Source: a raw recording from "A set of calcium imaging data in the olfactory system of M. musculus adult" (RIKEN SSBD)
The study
Two-photon GCaMP imaging in living adult mice, at several levels of the olfactory system, comparing activity during nasal airflow (natural breathing, artificial sniffing or continuous flow) and during odors at several dilutions.

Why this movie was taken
It is one trial of a series pairing the odor 'Hex' (hexanoic acid or hexanal, 1:100) with periodic or continuous airflow; this is a periodic trial, with one artificial sniff per 0.6 s. Filmed: olfactory bulb, mitral/tufted cells, probably their dendrites in glomeruli. Odor, dilution, airflow and structure are inferred from labels or signals. GCaMP (variant unrecorded) brightens when calcium rises. Both panels show the same 509 x 24 µm strip, 0.66 µm per displayed pixel. Top: fluorescence (gray). Bottom: dF/F against the mean of 47-52 s; black no change, red +30%, yellow +80%, white +150% or more, blue -25%, cyan -50%. 207 frames, 0.106 s apart, each the mean of 3 scans, from 47.0 to 68.8 s of a 76 s recording. Stimulus times are not recorded; odor onset near 54 s is inferred from other sampled trials; offset is unknown. The dF/F is blurred (4 µm); detector offset, motion and bleaching are uncorrected. Not chosen for its content; it may be uneventful.

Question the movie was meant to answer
Does mitral/tufted cell calcium change with the odor or with individual sniffs under periodic airflow, and if so when, where and in which direction?

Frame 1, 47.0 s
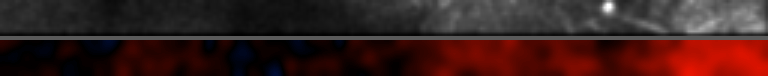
Mitral and tufted cells carry the olfactory bulb's output. Each principal dendrite typically ends in a tuft inside one glomerulus, where axons of sensory neurons sharing one odorant receptor release glutamate onto it. Periglomerular and short-axon cells there, and granule cells deeper down, inhibit the output cells, so an odor can raise or lower their calcium. Sensory neurons are known from other work to respond to airflow pressure as well as odorants, so each artificial sniff may drive the tufts even in clean air. This trial asks whether calcium follows the 0.6 s sniffs, the odor, or both.

Before the presumed odor, the cells are already unequally active. The bright, textured neuropil at one end of the strip, probably one or more glomerular tufts, holds calcium about 25-30% above its own 47-52 s mean. The neighbouring neuropil is raised more weakly, while the dim far half lies near its mean. A thin process, probably a dendrite, and a compact bright body, perhaps a small soma or a dendrite in cross-section, lie beside the active region, and the body itself shows little change. The elevation could be one airflow-driven sniff response or a slow decline from earlier activity; a single frame cannot separate them, but a repeat every 0.6 s would favour sniffing.

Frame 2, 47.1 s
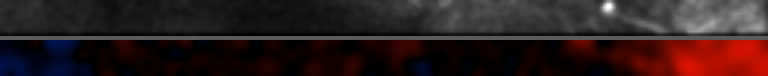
The two stretches of neuropil now part ways. The bright putative tuft keeps its calcium about 25-30% above its mean, while the intermediate neuropil beside it drops from roughly 10-15% above to near baseline within 0.1 s, and its raw fluorescence dims too. The far, dim end dips slightly below its mean, probably within noise for such weak signal.

If the drop is physiological, glutamate drive to those dendrites has probably paused between sniffs, letting pumps and buffers clear calcium, while the tuft's input lasts longer or its larger calcium load takes longer to clear. The fall is quick for GCaMP, though, whose decay usually takes a few hundred milliseconds, and the fine processes look slightly different between frames, so a small tissue shift could contribute. The split does argue against one uniform slow decline across the strip. Whether the neighbour rises again about 0.6 s after its last peak will test the sniff explanation.

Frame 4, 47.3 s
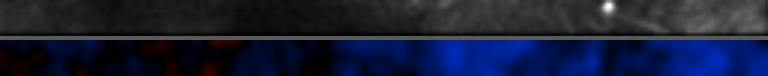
The putative tuft now follows its neighbour down, so its high calcium was a transient rather than a sustained state. Its signal falls from about 25% above its mean to 7% above and then about 13% below, all within 0.2 s. The neighbouring neuropil, which began dropping earlier, is already about 8% below its mean halfway through and then falls only a little further, to about 12% below. The dim far end stays near baseline, and the compact body barely changes.

Glutamate drive has probably lapsed between sniffs, ending about 0.1 s later in the tuft, perhaps because glomeruli differ in the timing of their sensory input or local inhibition. Because the reference averages peaks and troughs, these negative values mark a low point and do not by themselves show inhibition.

The staggered fall argues against one shared brightness change, and a slow decline no longer fits. Tissue features hold their lateral position, though a focus shift could still contribute. A rise recurring every 0.6 s has yet to be seen.

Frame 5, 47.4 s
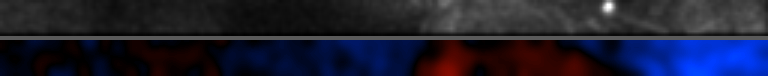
The intermediate neuropil has recovered within about 0.1 s, while the putative tuft sinks further, to about 20-25% below its mean. Calcium in the intermediate dendrites swings from roughly 12% below their mean to 5-10% above, with the margin facing the dim half at the upper end of that range; their raw fluorescence brightens too. The border between the two responses runs obliquely near the compact body and thin process, as if separating two glomerular territories.

A new volley of glutamate from sensory axons has probably opened receptors and calcium channels in the intermediate dendrites. They fell before the tuft and now rise before it, which suggests a phase lead in input or local inhibition. This rebound fits a sniff rhythm, but their last peak may precede the movie, so 0.6 s is untested. The rapid swing and changed texture leave a local focus shift possible. If the tuft is merely delayed, it should rise next.

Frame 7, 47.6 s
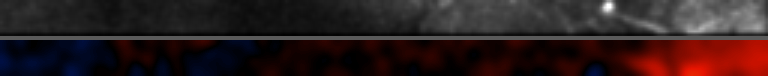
The putative tuft now rises, as the delayed-tuft idea predicted, and its calcium has completed roughly one sniff cycle. It climbs from 20-25% below its mean to near the mean within 0.1 s, then to about 20-30% above by 47.6 s. That nearly restores its level at 47.0-47.1 s, a return in about 0.5-0.6 s that matches the artificial sniff. Sensory axons have probably released a fresh volley of glutamate onto these dendrites.

The intermediate neuropil rises a little further, to about 10-20% above its mean, then drops back close to it while the tuft is still climbing. It therefore leads by roughly 0.1-0.2 s in both rise and fall, consistent with earlier sensory input or earlier local inhibition.

The thin process brightens with the tuft, so it may be a dendrite serving the same glomerulus, while the compact body barely changes. Since the process also looks sharper, breathing-linked focus movement remains possible. One cycle is suggestive; further repeats are needed.

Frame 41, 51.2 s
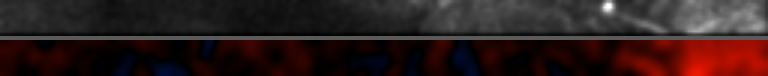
The mitral/tufted dendrites are still cycling at the sniff rate, with no lasting shift in calcium before the presumed odor. The putative tuft stands about 22% above its mean, as at 47.6 s, and the 3.6 s between holds six cycles of 0.60 s. Two companion trials with continuous airflow lack this regular cycle in either territory, so the pulsed flow itself is needed for it, probably through glutamate from pressure-sensitive sensory axons.

The order also persists. The intermediate neuropil dips first (about 10% below its mean by 50.8-50.9 s) and recovers by 51.0 s, just as the tuft reaches its low, about 23% below. The tuft then climbs to its high within 0.2 s, while its neighbour peaks at 51.1 s and falls back. Across the cycles so far the neighbour leads by about 0.13 s. A stable difference in input or inhibition timing between two glomeruli would explain this. The tuft's preceding high was only about 10% above its mean, so response size varies between sniffs.

The compact body stays steady while the thin process fades and returns with the tuft. Sniff-locked displacement along the strip is only about 0.05 µm, too small to explain the swings, but an airflow-locked change of focus could still contribute.

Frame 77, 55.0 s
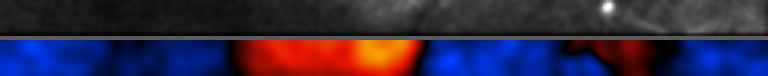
Odor input has probably now reached the bulb, strongly recruiting glomeruli that clean airflow had barely modulated while lowering calcium in others. In the formerly dim half, a stretch bordering the intermediate neuropil had swung by only a few percent with each sniff; it starts rising at 54.5 s, gains about 80% on average and over 100% toward that border within 0.1-0.2 s, and decays to about 35-50% by 55.0 s. The next stretch gains only about 30%, returns to baseline by about 54.9 s and slips some 10% below it. Their sharp edges and widths of roughly 110 and 90 µm suggest separate glomeruli whose sensory axons bind this odorant with different strength.

The intermediate neuropil stays about 5-15% below its mean for a whole cycle: the sniff peak due at 54.7 s, normally 10-15% above, never clears the mean, so this is a genuine lowering rather than a sniff trough. The putative tuft still cycles, but peaks only about 5% above its mean instead of 25%. Interneurons driven by the active glomeruli may inhibit these dendrites. Reduced sensory input is at least as plausible, since elsewhere lowered mitral/tufted calcium nearly always came with lowered glutamate release onto them (PMC8059884). The far end also drops, by about 17%. Opposite changes across a fixed border argue against focus movement. Dendrites around the compact body rise modestly and briefly. Whether each sniff renews the odor response remains open.

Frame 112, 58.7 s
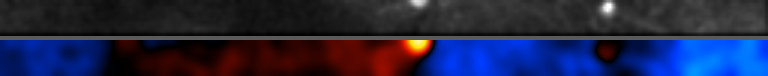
Odor excitation now arrives as a burst every 0.6 s, so the response is renewed, as the 55.0 s frames left open. In the latest full burst both recruited stretches climb together from near or just below baseline at 58.1 s, peak at 58.2-58.3 s and fall most of the way back by 58.6 s, the farther one sooner. The nearer gains about 60% on average and the farther about 40%. The airflow pulse may not set this rhythm: in companion trials with continuous airflow the same bursts recur at the same interval, so the odor itself was probably delivered in pulses. The two stretches also diverge, for the nearer one's peaks have shrunk by about 30% since 55.3 s while the farther one's have grown by about a third. Adaptation or synaptic depression may be weakening one input while the other facilitates.

A second compact body, probably a soma or a dendrite in cross-section, has brightened at their border with the intermediate neuropil. Its low between bursts climbs from about 10% above its reference at 55.7 s to about 100% at 58.7 s, and its peaks reach the top of the 150% scale, so it probably sums calcium across bursts. The original body brightens by only about 10%.

The putative tuft still cycles, but over little more than half its usual range, from about 30% below its mean to about 10% below, and its neighbour stays lowered by 10-20%. Lateral inhibition or weaker sensory release would fit; bleaching could add to it.

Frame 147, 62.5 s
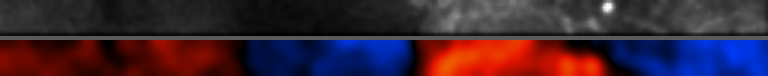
Odor drive has probably ended, since no burst follows the one at 60.0-60.1 s, and the bulb has returned to airflow-driven cycling with a rebalanced pattern of calcium. The nearer recruited stretch no longer peaks with each sniff; it falls below its reference by 60.6 s and stays about 10-15% below. Lingering inhibition, afterhyperpolarization or reduced sensory release could explain this undershoot. The second compact body, still about 90% above its reference at 60.5 s, is below 10% by 61.6 s, consistent with its summed calcium having cleared.

The previously lowered dendrites have recovered. The intermediate neuropil returns to its mean at 60.6-60.7 s, then peaks 20-25% above it from 61.3 s; at 62.5 s it reaches about 30% on average and over 40% in places, twice its earlier sniff peaks. Release from lateral inhibition, rebound excitability or enhanced sensory release could each contribute. The putative tuft again rises about 15% above its mean by 60.9 s, which argues against bleaching as the main cause of its earlier decline, and it still lags its neighbour by 0.1-0.2 s.

The farther stretch undershoots by about 17% at 61.1 s, then climbs above its reference by 61.9 s and follows the sniffs, swinging between about 2% and 12% above. The far end turns from 10-15% below to about 10% above with little rhythm, so recovery differs between territories.

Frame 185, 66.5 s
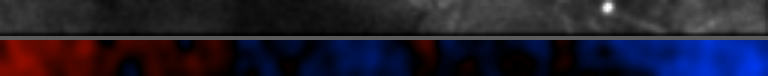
The bulb keeps cycling with the airflow, but the odor's after-effects fade at different rates. The intermediate neuropil still peaks about 25-30% above its mean with each sniff, hardly less than at 62.5 s and about twice its pre-odor peaks. Its swing is only slightly larger than before odor; mostly its whole cycle has been lifted by about 10%, so a lasting gain in tonic drive or release from inhibition fits better than a brief rebound. Companion trials show the same lift after odor, including those with continuous airflow. The putative tuft swings from about 25% below its mean to 15-30% above, close to its pre-odor range, and still peaks 0.1-0.2 s after its neighbour. This recovery further supports reversible suppression over bleaching, and the preserved lag suggests that the odor did not lastingly reset the two glomeruli's timing.

The nearer recruited stretch no longer stays depressed throughout: from about 63.7 s its undershoot lifts and a weak airflow rhythm returns, moving it from about 5% below its reference to 5% above by 66 s. The second compact body stays quiet. The farther stretch and far end remain about 5-15% raised with weak rhythm. Because both rose after the odor ended, and do so in the companion trials too, an odor after-effect explains this better than slow baseline drift.

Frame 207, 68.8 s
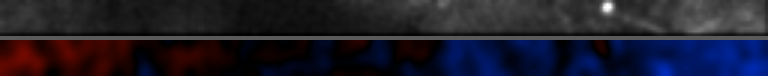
The output cells end the movie following airflow, with each artificial sniff probably sending a staggered volley of sensory glutamate through the glomeruli. The intermediate neuropil jumps from just below its mean at 68.3 s to about 15% above at 68.4-68.5 s, a smaller peak than the 20-25% of the sniffs just before, while the putative tuft starts from its low, about 23% below. The tuft then rises to about 17% above by 68.6 s as its neighbour declines, and both are below their means by 68.8 s.

The nearer recruited stretch has recovered: over the last sniffs it swings from a few percent below its reference to about 5-10% above. Its undershoot has given way to a weak airflow modulation, slightly larger than before the odor and much smaller than its odor responses. The far end is still raised about 5-10% with little rhythm. That lasts too long for uncleared calcium, and a rise that began at odor offset and is slowly shrinking points to altered tonic activity or sensory input rather than drift.

Calcium therefore followed sniffs in the two original territories throughout, while the presumed odor reversibly changed which territories responded and how strongly; airflow-locked focus movement may still contribute to the swings.

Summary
Mitral and tufted dendrites collect glutamate from sensory axons in glomeruli, while local interneurons shape their calcium. Before odor (47.0-54.4 s), two neighboring territories cycle every 0.60 s. The intermediate neuropil leads the putative tuft by about 0.13 s, probably through differently timed airflow input or inhibition. The dim stretches move by only a few percent.

At about 54.5 s, odor probably recruits two dim stretches, each roughly a glomerulus wide. Ten bursts follow, one per 0.6 s, the last at about 60.1 s. The nearer stretch's bursts shrink by about a third while the farther one's grow. A compact body at the border brightens burst by burst, as if summing calcium. Meanwhile calcium falls in the intermediate neuropil, the tuft and the far end, through lateral inhibition, weaker sensory release or both.

After the last burst, the nearer stretch stays about 10% below its reference until about 63.7 s. The tuft's peaks recover by 60.9 s. The intermediate neuropil overshoots, peaking 20-30% above its mean from 61.3 s until about 68 s, and the farther stretch and far end settle above their references. By 66-68.8 s the original territories cycle in their earlier order, and the nearer stretch regains weak rhythm.

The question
Yes for both, in directions that depend on territory. Airflow: the tuft and intermediate neuropil cycle at 0.60 s before odor (47.0-54.4 s) and after it. Two companion continuous-flow trials lack this regular cycle, and a companion periodic trial repeats it with the same lag. Odor: the two dim stretches burst from 54.5 to 60.1 s, while the tuft, intermediate neuropil and far end fall; all three companion trials show the same map. The 0.6 s spacing of the odor bursts does not prove that sniffs pace them, because they keep that spacing under continuous airflow, where the odor was probably pulsed. Stimulus times remain inferred. Movement along the strip in step with the sniff is about 0.05 µm, but focus movement in depth is not measured, so part of the airflow swing could still be mechanical.

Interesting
1. Neighboring territories keep a lag of 0.12-0.15 s before, during and after odor, and the companion periodic trial gives nearly the same value. Glomeruli may have fixed sniff phases set by receptor input or inhibition. Confidence is good for the lag, low for its cause; because the signal is periodic, "leading" could also be a long delay. Faster imaging of a single isolated sniff with a calcium-insensitive reference dye, then local GABA receptor block, would test this.

2. After odor, the excited nearer stretch falls for about 3 s while the formerly lowered intermediate neuropil is lifted by about 10% on average for at least 7 s. All four trials show this, so it is unlikely to be drift. Reciprocal inhibition, afterhyperpolarization or changed sensory release could be responsible. In other imaging, lowered mitral/tufted calcium nearly always came with lowered glutamate input (PMC8059884), so inhibition should not be assumed. Glutamate imaging of sensory input with interneuron silencing could separate these causes.

3. The nearer stretch's bursts weaken by about a third and return closer to baseline, in both periodic trials less so than they began, but hold more nearly steady under continuous airflow. The farther stretch's bursts grow. Falling odor concentration alone would not explain opposite trends. Confidence is moderate, with two trials per condition; receptor adaptation, presynaptic inhibition or an effect of the airflow pattern could contribute. Measuring odor delivery while imaging sensory axons and output dendrites together would locate the change.

